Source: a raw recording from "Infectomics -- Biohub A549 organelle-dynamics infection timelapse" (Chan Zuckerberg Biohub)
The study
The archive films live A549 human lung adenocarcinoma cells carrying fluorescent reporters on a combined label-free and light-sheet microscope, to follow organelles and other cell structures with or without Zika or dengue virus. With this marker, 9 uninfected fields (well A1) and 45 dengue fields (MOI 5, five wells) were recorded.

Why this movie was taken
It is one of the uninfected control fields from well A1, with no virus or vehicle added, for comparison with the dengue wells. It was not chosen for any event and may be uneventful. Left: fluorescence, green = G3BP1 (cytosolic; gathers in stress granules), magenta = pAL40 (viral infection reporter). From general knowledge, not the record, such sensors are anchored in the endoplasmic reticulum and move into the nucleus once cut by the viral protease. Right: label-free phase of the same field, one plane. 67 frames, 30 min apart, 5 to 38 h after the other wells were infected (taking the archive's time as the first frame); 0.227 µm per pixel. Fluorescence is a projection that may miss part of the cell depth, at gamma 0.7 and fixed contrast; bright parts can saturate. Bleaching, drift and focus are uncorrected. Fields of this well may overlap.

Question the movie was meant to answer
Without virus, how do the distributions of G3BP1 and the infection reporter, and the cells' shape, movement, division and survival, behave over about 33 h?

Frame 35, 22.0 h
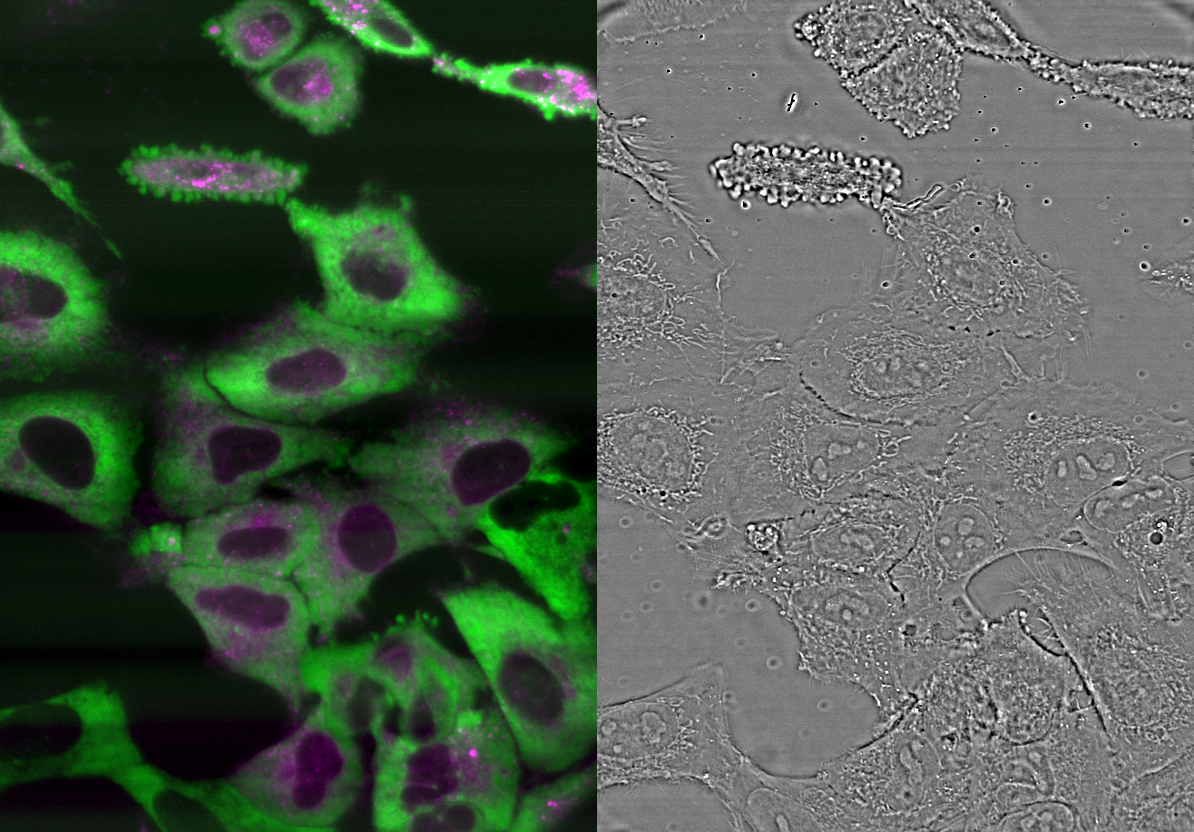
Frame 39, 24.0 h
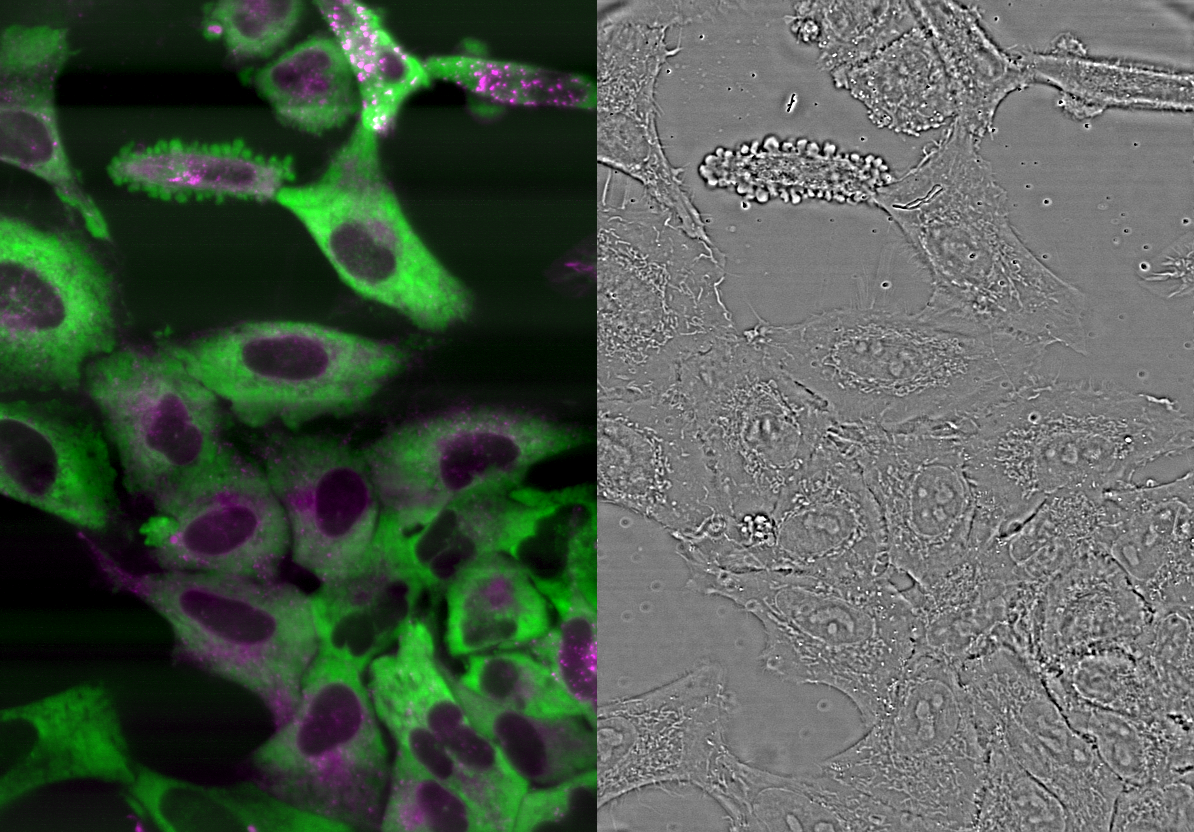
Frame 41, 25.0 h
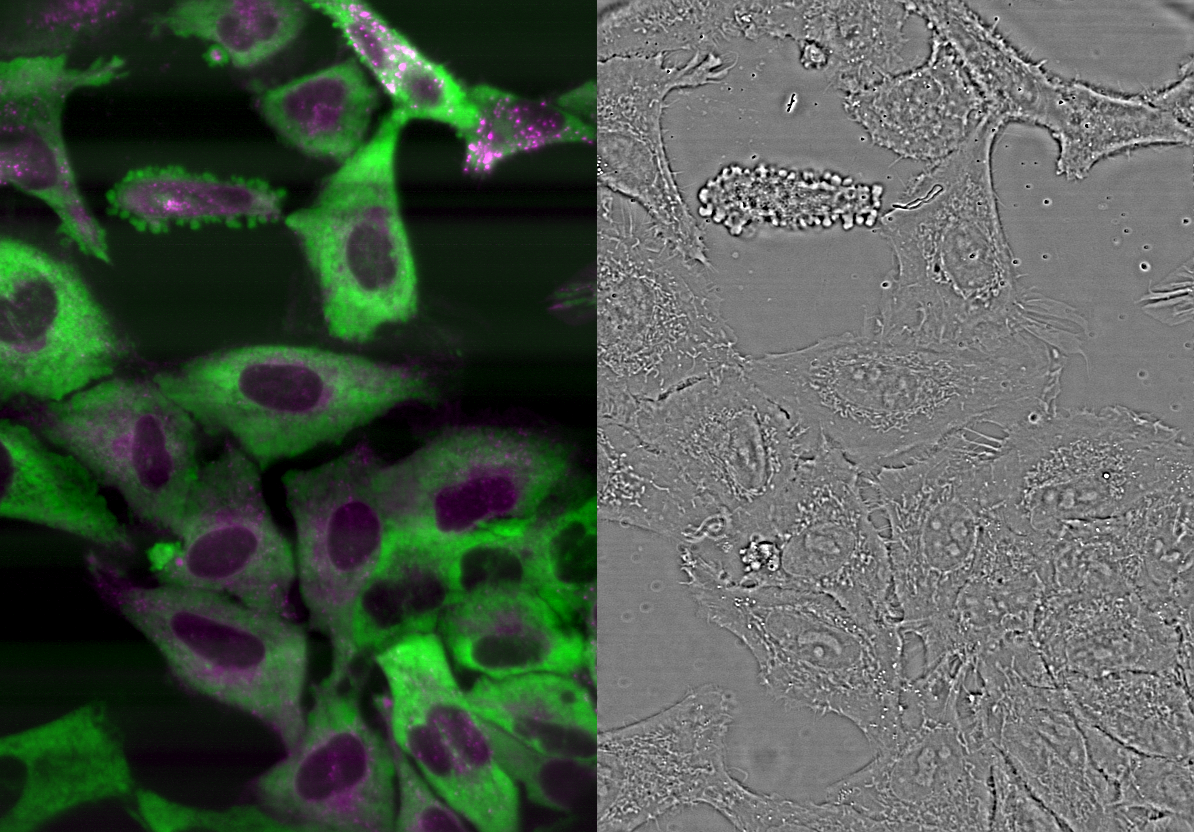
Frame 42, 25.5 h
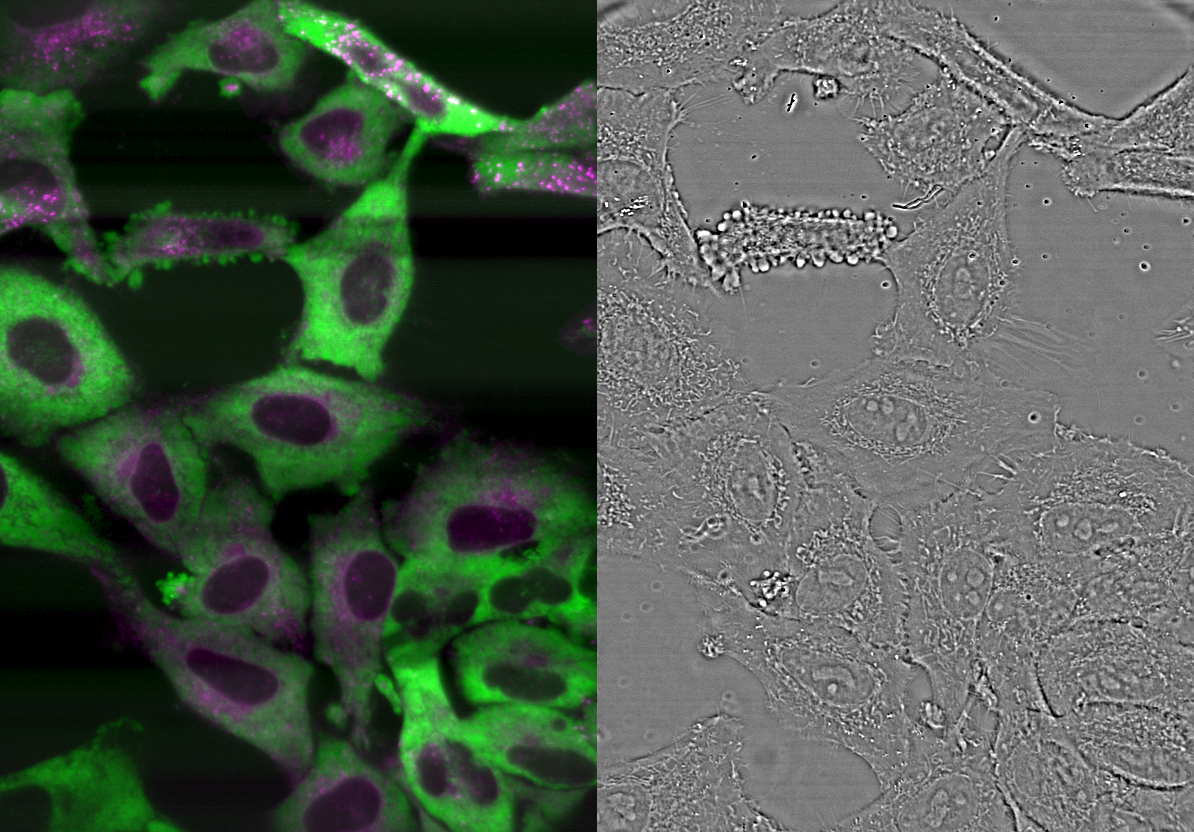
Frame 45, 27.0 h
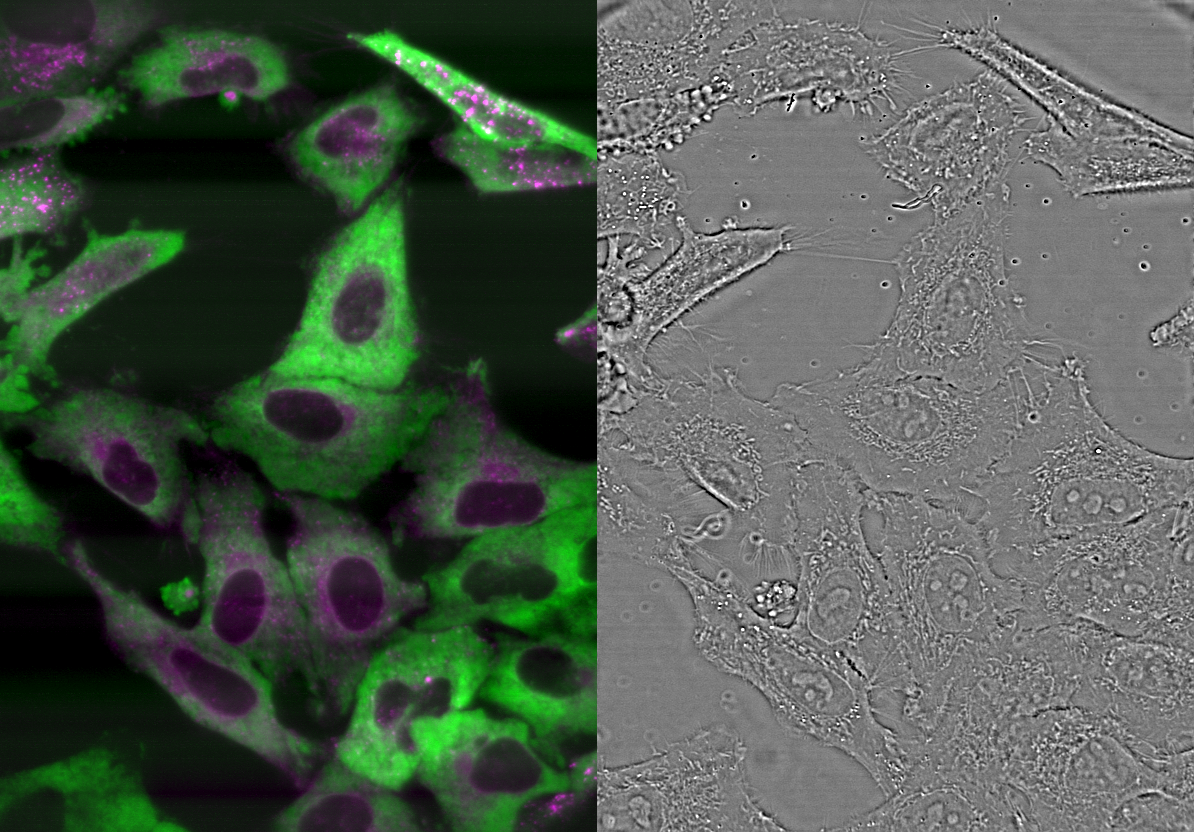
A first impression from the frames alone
A small cytoplasmic body loses its G3BP1 signal but stays visible in phase, possibly after engulfment. Frames: from about 21 h a compact, knobbly body much smaller than a mitotic cell sits at the group's edge, G3BP1-filled and strongly textured in phase. It keeps G3BP1 through about 27.5 h, is small and weak at 28.5 h, and is not evident from about 29.5 h. A similar textured body remains in phase over the cells until about 33 h. Established: engulfed fragments are acidified and degraded, which dims many fluorescent proteins. Inference: a neighbour may have taken up an anucleate fragment shed by a retracting cell and digested its cytosol first. This would be a clearance event the notes leave as 'unknown origin'. Simple leakage, bleaching or loss from the projected depth could look the same.

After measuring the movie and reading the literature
The small cell fragment never lost its green
A small, apparently nucleus-free piece of cell did not lose its green G3BP1 signal as first thought: it can be followed in green to the end of the film, and only looked faded when it lay beside equally green cells while that part of the picture was dim.

The first reader saw a small cytoplasmic body keep G3BP1 until about 27.5 h, lose it by 29.5 h and persist in phase, and suggested engulfment and digestion by a neighbour. No z-stack or acid-organelle marker is available, so whether the body is inside or outside a cell cannot be tested here.

The body is real and the late phase object is the same one: compact, knobbly, roughly 6-8 µm across, no nucleus visible. It can be traced to frames 2-3, less surely while over a cell at frames 16-30.

The loss of G3BP1 is not real. Green is visible in every frame 33-67. My first measurement chose the brightest nearby green, which inflates the result (random cell points score 1.39). Centring on phase texture alone removes that bias (null 0.95): the body exceeds same-row cells in 60 of 66 frames, and in 9 of 9 frames between 49 and 57, where it was called absent (ratio 1.24-2.16). 

The body does dim: its phase-centred signal goes 0.38, 0.22, 0.29, 0.18, 0.33 across frames 33-47, 48-53, 54-58, 59-64 and 65-67. Cells in the same rows go 0.22, 0.13, 0.16, 0.13, 0.19, and both recover. Digestion, leakage or bleaching would not reverse. Shifting dark bands suggest uneven illumination or projection; this cause is inferred, and the frame-to-frame correlation is only 0.46, so depth or shape changes may add to it. Against everything around it the ratio was 0.83-0.94 at frames 50-52, which explains why the eye lost it. The still-frame display and projection could therefore by themselves have produced the finding.

Cells that digest corpses quench green fluorescent protein in acid phagosomes (PMC11024195); whether this G3BP1 tag is equally acid-sensitive is unknown. Dark gaps beside the body in several late frames put it at a cell edge.

A second body with a green rim and magenta core is visible in 67 of 67 frames. Both resemble blebbisomes, 5-20 µm fragments that bleb for days (PMC11906356), but I did not see their birth, bleb cycles or organelles. An apoptotic body or tethered lobe remains possible.

No comparable lasting body was seen in sampled frames of 5 other movies, a weak absence because the detector was insensitive. The record has no paper.

Conclusion: body confirmed; fading and clearance not. Low interest.

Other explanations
1) Engulfed and digested, G3BP1 lost first (first reader): under 5%. For: it overlaps cells at 16-30 and 49-58, and signal halves at 48-53. Against: it never falls to the cell level at the phase-defined place in 49-57 and it recovers.
2) Engulfed but not acidified: about 10%. For: overlap in projection. Against: dark gaps beside it in several late frames.
3) Bleaching: under 3% as cause of the dips; they reverse, and median cell signal falls only from 0.263 to 0.233 between frames 33 and 67.
4) Leakage: under 3%; a leaked body would not refill.
5) Late phase body a different object: about 5%. The whole field seems to jump at frames 41-42 (body y 548 to 587; second body too), but the body is recognised on both sides.
6) Apoptotic body: about 15%. For: size, knobbly form. Against: no death seen producing it; long retention of cytosolic protein. Its birth precedes the film or its first frames, so this is not excluded.
7) Tethered lobe of a neighbour: about 15%; no lasting stalk seen, but a thin one could be missed.

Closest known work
PMC11906356 (opened by passages): blebbisomes, 5-20 µm blebbing bodies without a definable nucleus, left behind by a single cell retraction, that bleb 'for days'. Same: size range, knobbly outline, no evident nucleus, long persistence. Differs: they showed birth, organelles and working mitochondria; the passages read name breast, colorectal, glioblastoma, melanoma, fibroblast and cardiomyocyte sources, no A549 found. Left as new: at most another cell line and G3BP1 retention, in 2 bodies of one field.
PMC12905855 (opened by passages): review; A549 found only for a dye labelling large vesicles.
PMC11024195 (opened by passages): green protein is quenched in acid phagosomes, with eGFP lowest at 6 h; the digestion idea predicts this and it was not seen here.
PMC12540046, PMC7240733, PMC12528690, PMC4552846 (not opened, abstracts only): blebbisome commentary, macrolets, apoptotic footprints, blebbing anucleate fragments.

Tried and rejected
Surround-based ratio: mixes nuclei, gaps and bright cells. Green-maximum centring: its random-point null is 1.39, so replaced by phase-only centring. Automatic detector: missed most of the known body. Candidate bodies in two other A1 fields were a retracting tip and a transient protrusion. Bleaching and leakage rejected because the dimming reverses.

